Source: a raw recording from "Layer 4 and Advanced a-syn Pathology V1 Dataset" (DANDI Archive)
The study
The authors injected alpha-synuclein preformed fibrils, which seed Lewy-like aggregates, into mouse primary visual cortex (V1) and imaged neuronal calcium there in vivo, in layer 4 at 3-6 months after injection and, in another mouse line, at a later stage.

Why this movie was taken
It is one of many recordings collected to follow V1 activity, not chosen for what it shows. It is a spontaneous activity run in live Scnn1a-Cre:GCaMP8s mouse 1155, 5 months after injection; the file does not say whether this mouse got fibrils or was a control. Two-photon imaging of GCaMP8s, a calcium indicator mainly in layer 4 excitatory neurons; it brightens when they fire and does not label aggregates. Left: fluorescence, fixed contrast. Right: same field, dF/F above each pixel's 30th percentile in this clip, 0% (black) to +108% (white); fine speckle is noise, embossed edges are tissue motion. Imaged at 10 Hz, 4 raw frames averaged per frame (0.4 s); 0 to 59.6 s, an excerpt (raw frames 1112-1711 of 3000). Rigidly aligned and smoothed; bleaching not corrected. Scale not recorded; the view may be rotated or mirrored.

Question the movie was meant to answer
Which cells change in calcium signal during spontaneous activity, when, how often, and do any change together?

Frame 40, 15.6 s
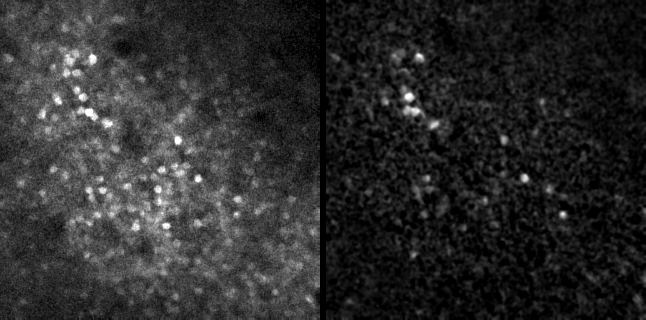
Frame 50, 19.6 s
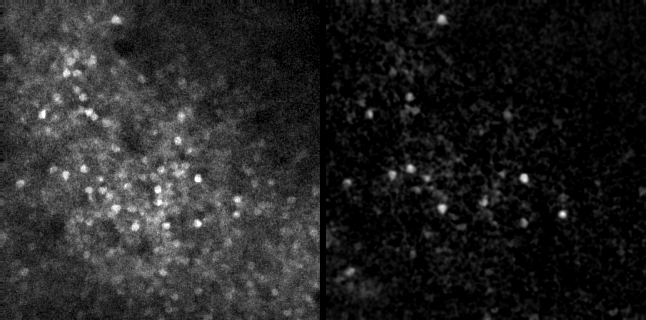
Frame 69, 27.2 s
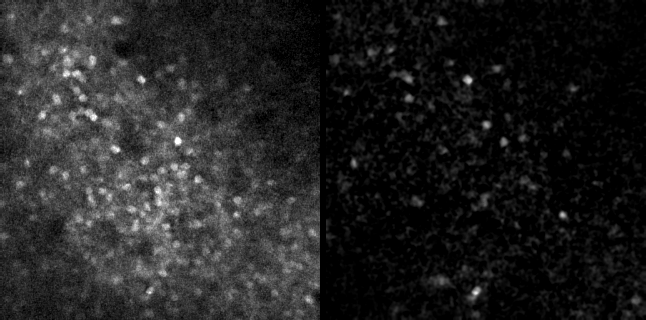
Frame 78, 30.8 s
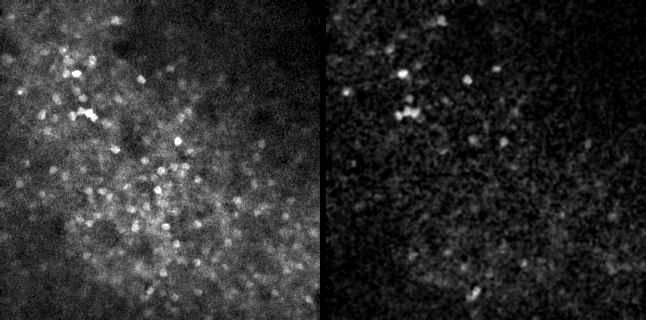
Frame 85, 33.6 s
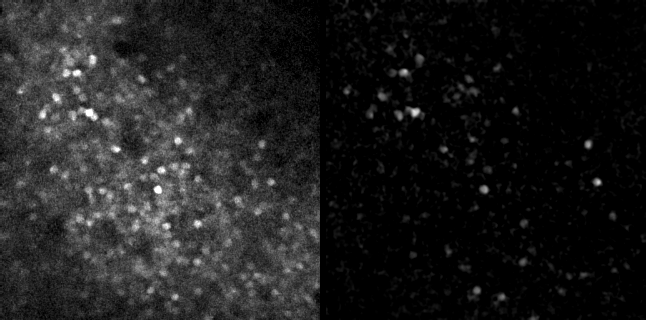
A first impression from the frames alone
Three separated layer 4 neurons repeatedly change together, downward as well as upward. The notes record a shared dip at 14.0 s, staggered rises over 34.0-34.8 s and a shared jump at 42.8 s. The right-hand pair also jumps alone at 38.4 s. Their frame-to-frame changes were reported as correlated at 0.4-0.5 without lag, beyond shuffles. Non-neighbours sharing drops are harder to explain by optical spillover than touching cells. Each also fires alone, so any link is partial. A loose ensemble or common thalamic input is inference. The trio was partly chosen after seeing the traces.

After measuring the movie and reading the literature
Three separated visual cortex neurons loosely co-fire
In one minute of spontaneous activity, three separated neurons in mouse visual cortex brightened together a few times, more often than chance, but a shared dimming beyond normal decay was seen only once.

The needed held-out test could not be run, and the downward half of the claim failed its test. What remains is a modest link between three neurons.

Segmenting 210 cells and asking which moved at the named frames returned two cells right of the central cluster and one at its left, 52 to 121 pixels apart. Their frame-to-frame changes correlate at 0.43 in every pair, peaking at zero lag, as the reader reported. Averaging into 0.4 s frames hides shorter lags.

Part of this is common brightness fluctuation: all pairs average 0.145. With neuropil, population signal and residual motion removed, 0.34-0.41 remains, and no other distance-matched trio among 45,351 has all three pairs as strong, though raw mean correlation ties or exceeds it in 3 others. Because the trio was picked, I searched all far trios in data shifted within blocks: 0 of 100 and 1 of 100 runs matched it. A map seeded on any two cells shows the third as a compact soma. Triple rises occur in 4 of 149 steps against 0.18 expected.

Falling together is much weaker. Two of 149 steps are triple falls. Modelling ordinary decay leaves one, at 14.0 s, and no significant fall correlation between the right-hand pair. About as many cells fell in that frame as noise predicts, and about 0.5% of active far trios have a shared dip as deep. So "repeatedly downward" is not supported, and decay after shared rises is the likelier account.

The trio is also not a uniform unit. One pair (A and C) keeps its link in all four segments. The other two are near zero in the first 14 s and weak in the last 17 s, though signals there at the end are small. The 38.4 s event is led by the right-hand pair, with C weakly joining. Each cell also changes apart from the others.

The other two movies of this mouse show different fields, by a registration that works on a positive control. In 3 of 4 other movies, dispersed trios also exceed shift nulls, so the pattern is not peculiar to this field.

Best reading: loose co-activation in ordinary spontaneous activity. Its cause, whether thalamic, recurrent, visual or behavioural, is untested, and injection status is unrecorded, so nothing can be said about synuclein.

The nearest opened paper, PMC8376248, already describes spontaneous coactive ensembles in V1 with the same kind of shift test. Only the layer and dataset differ. No source paper was found.

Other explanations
1) Chance selection among many slow, independent transients: about 0.15. For: few events; single events match about 0.5-0.7% of active far trios; AB and BC rest on the middle of the clip. Against: block-shift search over all far trios, 0/100 and 1/100.
2) Axial motion or brightness fluctuation: about 0.05. For: field brightness varies by about 10%, all-pair raw mean r 0.145; axial motion was not measured directly. Against: residual lateral shift 0.6 px or less, normal sharpness at 14.0 s, survival of 10-component removal.
3) Neuropil or optical spillover: about 0.02. Against: 52-121 px separation and soma-shaped maps.
4) Shared falls as decay after shared rises (a rival only for the downward part): about 0.7. For: modelling decay leaves 1 triple fall and no AB fall correlation. Against: the 14.0 s dip survives (z -1.8,-2.7,-2.2) and AC falls stay correlated (0.31).
5) Fibril-induced synchrony: under 0.05, untestable; injection status is not stored.

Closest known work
Nearest: PMC8376248 (opened by passages): repeatedly coactive ensembles in mouse V1 in spontaneous activity, functional links tested by circular shifts. Same phenomenon and test. Differs: layer 2/3, 5-min sessions tracked over weeks. Left as new: only that such loose groups appear in a mainly layer 4 field of this dataset, which is a change of setting.
PMC8643497 (opened by passages): fibril-seeded mice, layer 2/3 somatosensory cortex, 10 Hz; pairwise correlation unchanged when stationary, raised during whisking. Differs in area, layer and seeding site.
PMC11015011 (opened by passages): V1 ensembles include inactivated cells with faster calcium decay; stimulus-locked, and opposite in sign to the active group.
PMC6901683 (opened by passages): pairwise correlations in layer 4 of auditory cortex; tone-evoked.
PMC4725109 (not opened, abstract only): pairwise correlations in cat V1 including ongoing activity.

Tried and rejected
Registering the other 1155 runs for held-out data: no match, working positive control. The first global regression (third version) was on levels, omitted neuropil despite its label and inflated correlations (AC 0.63); replaced. A fourth member at (198,223) is weak, 0.25-0.31. My frame-level "solo" list counted steps inside the staggered onset (11.2, 12.0, 12.8 s); replaced by longer windows. Saturation is 0.1% of pixels across both panels; no duplicate consecutive frames.
Processing: averaging four frames and rigid alignment act on the whole field and cannot plausibly pick out three somata, but averaging hides lags under 0.4 s, so "no lag" is limited to that. I used the left panel, so the right panel's per-pixel baseline is not the cause. Excerpting to one minute limits the number of events and could make a passing coincidence look like a group.

